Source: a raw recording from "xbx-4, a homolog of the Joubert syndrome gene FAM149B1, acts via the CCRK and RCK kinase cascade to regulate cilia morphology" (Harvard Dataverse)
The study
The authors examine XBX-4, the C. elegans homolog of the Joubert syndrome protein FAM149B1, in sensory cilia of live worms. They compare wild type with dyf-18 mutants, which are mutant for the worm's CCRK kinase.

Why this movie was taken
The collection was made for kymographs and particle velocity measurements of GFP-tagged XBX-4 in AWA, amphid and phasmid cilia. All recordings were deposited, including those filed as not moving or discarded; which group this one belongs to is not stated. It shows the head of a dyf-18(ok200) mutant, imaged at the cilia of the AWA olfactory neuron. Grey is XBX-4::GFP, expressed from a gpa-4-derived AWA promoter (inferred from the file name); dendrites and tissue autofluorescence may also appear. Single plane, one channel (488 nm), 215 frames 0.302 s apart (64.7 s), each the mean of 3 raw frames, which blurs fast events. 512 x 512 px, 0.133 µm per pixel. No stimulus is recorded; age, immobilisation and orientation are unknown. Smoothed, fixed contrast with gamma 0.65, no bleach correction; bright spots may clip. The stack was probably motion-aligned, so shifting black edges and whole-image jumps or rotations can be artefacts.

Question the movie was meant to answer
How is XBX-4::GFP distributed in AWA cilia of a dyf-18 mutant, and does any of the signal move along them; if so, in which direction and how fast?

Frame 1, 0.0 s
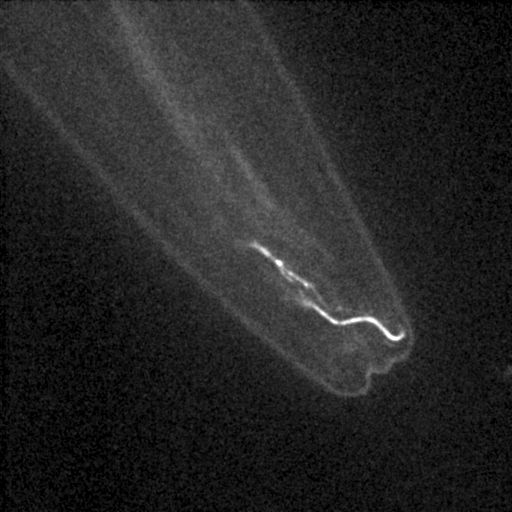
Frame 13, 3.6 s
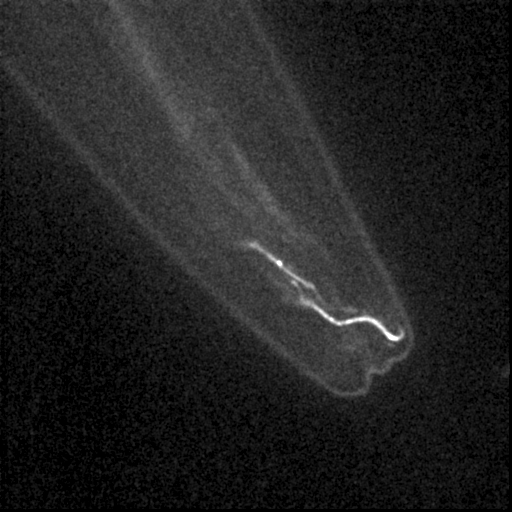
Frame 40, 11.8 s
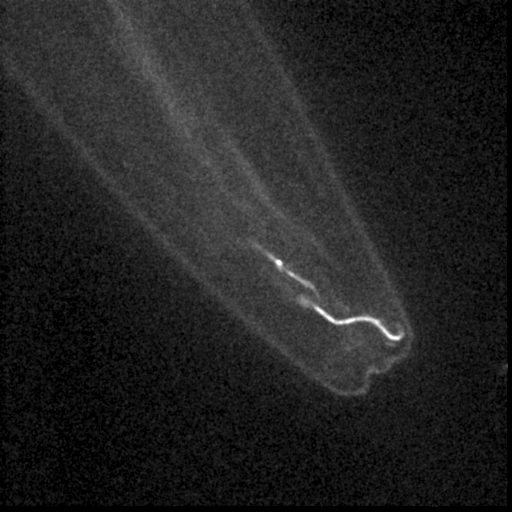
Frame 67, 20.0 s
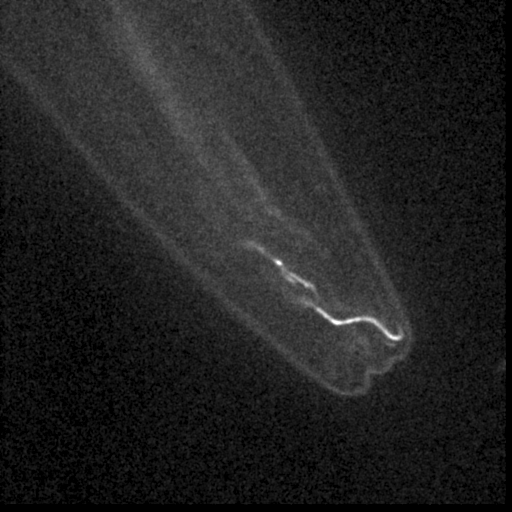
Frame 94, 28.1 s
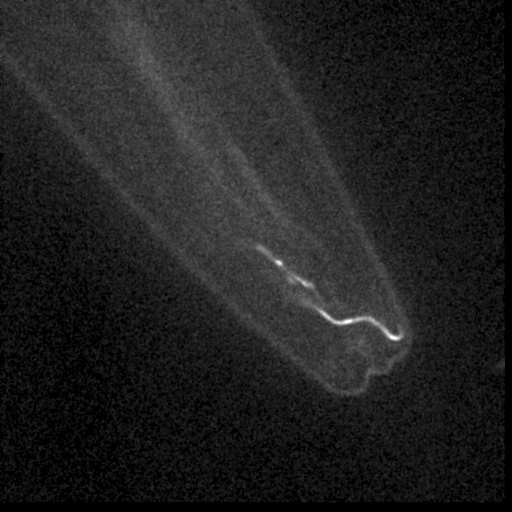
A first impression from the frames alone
A fixed XBX-4 accumulation sits mid-process while moving cargo appears to pass it. Frames: the punctum is the same compact spot from 0.0 to 64.7 s, while neighbouring segments refill and empty. Notes: side pools emerge on its far side near the expected time, and it brightens by about 10% when some arrive (about 23 and 40.5 s). Inference: it could be a branch point, the tip of a folded-back branch, an axonemal end, or a membrane swelling that retains XBX-4. A stable store that does not block traffic is not explained by the background, and accumulation at microtubule ends would be relevant to a kinase mutant with altered axoneme stability.

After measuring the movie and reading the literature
Fixed cilium spot that slow cargo passes
In one mutant worm a bright spot of a cilium protein stays in place for a minute while slow pulses of the same protein run past it without pausing and a faster lane cannot be followed beyond it, but whether the spot is a branch end, a junction or two overlapping processes cannot be told from a single plane.

What cannot be tested comes first. One focal plane and one colour cannot show whether two processes join, touch or merely overlap, and the paper could not be opened. My test of a folded-back branch feeding the fast strand came out against it.

A spot of XBX-4::GFP stays in place in 215 of 215 frames. Two thin strands meet there. Cargo on both runs away from the nose: about 0.6 µm/s on the side strand, about 1.4 µm/s on the upper strand, and 0.65 µm/s beyond, stable in all four quarters of the movie.

The firmest result is that slow cargo passes the spot. Four of six testable pulses reappear beyond it within 1 s of the time expected at constant speed (chance 1.4), and the whole-trace lag of 7.55 s leaves no room for a pause. Fast pulses do not do this: 4 of 15 match if they slow beyond the spot and 6 of 16 if they do not, near chance. Passage as strong as the slow lane's would be found 72% of the time; weaker passage would be missed.

Is the spot a store? The evidence is weak. It fades like the upper strand, its claimed brightenings are clipped or within noise, and with equal boxes it is only 1.44-1.63 times the two strands together, close to the sum of all three processes. This raises plain overlap to about 20%. I still slightly favour the end of the fast strand lying beside a slow process (40%), because the spot is compact and fast pulses are not followed beyond. A junction has about 25%: more signal lies beyond than the side strand appears to supply.

Fixed bulbs occur in 3 of 3 other dyf-18 movies, but only 2 of their 5 bulbs are clear free ends, and 1 of 2 wild types has a similar bead. So the spot is not shown to be specific to the mutant. A posterior lane of similar speed near a bulb appears in 1 of 5 movies; the passing itself was found in none, mostly because it could not be tested.

Loss of human CCRK gives bulged tips loaded with transport proteins (PMC8500422), and DYF-18 shapes AWA cilia (PMC9391949). What remains new is small: in one worm, slow cargo passes a fixed spot unhindered beside a lane twice as fast.

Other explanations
1. True junction: strands merge and some XBX-4 is retained. About 25%. For: the upper lane correlates with the spot; signal beyond exceeds the side strand. Against: slow cargo does not pause; fast pulses do not predict those beyond.
2. Optical overlap or a process turning along the optical axis, with no accumulation. About 20%, raised. For: the spot is only 1.44-1.63 times the two strands' sum and about equal to all three processes' sum; the process behind is out of focus. Against: two strands converging at a shallow angle should brighten gradually, not in a 0.72 µm point; the spot fades with no change of position.
3. Ectopic branch from the ciliary base with a membrane swelling. About 13%. For: oppositely directed motion diverges near (305, 301), probably the base; such branches are known in AWA of IFT mutants. It may describe the side process even if the best reading holds for the fast strand. Not testable without a membrane marker.
4. Alignment, averaging or display artefact. About 2%. Three-frame averaging blurs but cannot make a fixed spot; gamma and clipping flatten its early brightness and hide early changes; alignment cannot make opposite directions in one frame. Single-plane imaging is the real limit and belongs to rival 2.

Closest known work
Nearest opened: PMC8500422 (passages). Human CCRK-knockout cells accumulate IFT proteins at bulged ciliary tips. Same: CCRK loss, fixed accumulation. Differs: mammalian cells, other proteins, true tips; here a tip is not shown.
PMC9391949 (opened): dyf-18 loss elongates cilia; DYF-18 shapes AWA cilia; AWA cilia lack clear middle and distal segments; one legend marks dendritic branches. No XBX-4 imaging or transport.
PMC11593760 (opened, passages): ectopic branches at the AWA ciliary base in IFT mutants. Different mutants and marker.
PMC11217292 (opened, passages): OSM-3 puncta at tips of ectopic neurites; states the kinesin-II to OSM-3 hand-over. Hyperactive kinesin, outside cilia.
Abstracts only: PMC3555962, OSM-3 alone is faster in distal segments; PMC3555793, DYF-5 in length and IFT; PMC8492061, cargo budding from tips and base.
Left as new: slow XBX-4 cargo passing a fixed spot without pause beside a lane twice as fast, in one worm.

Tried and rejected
Fold-back link through the knob: not supported (r 0.16-0.29; r 0.35 against null95 0.37 at a wrong-signed lag). A knob-to-beyond correlation of 0.51 passed its null (0.43) at a wrong-signed lag of -13.3 s, so single lag-scanned p values here deserve caution; the pulse-matching test is the firmer one. Brightening at 23 and 40.5 s: clipped or within about 1.3 SD. Slow-turnover store: no. 'Far brighter than the strands', in my first version, compared unequal boxes; with equal boxes the ratio is 1.44-1.63. Part of the side path next to the spot (7.2-9 µm) read 1.2 µm/s because the sampling band caught the upper strand; narrow paths gave 0.6. Kymographs of 033, 044, wild type 052 and one 024 path scored both directions equally (flicker or focus), so they are uninformative.

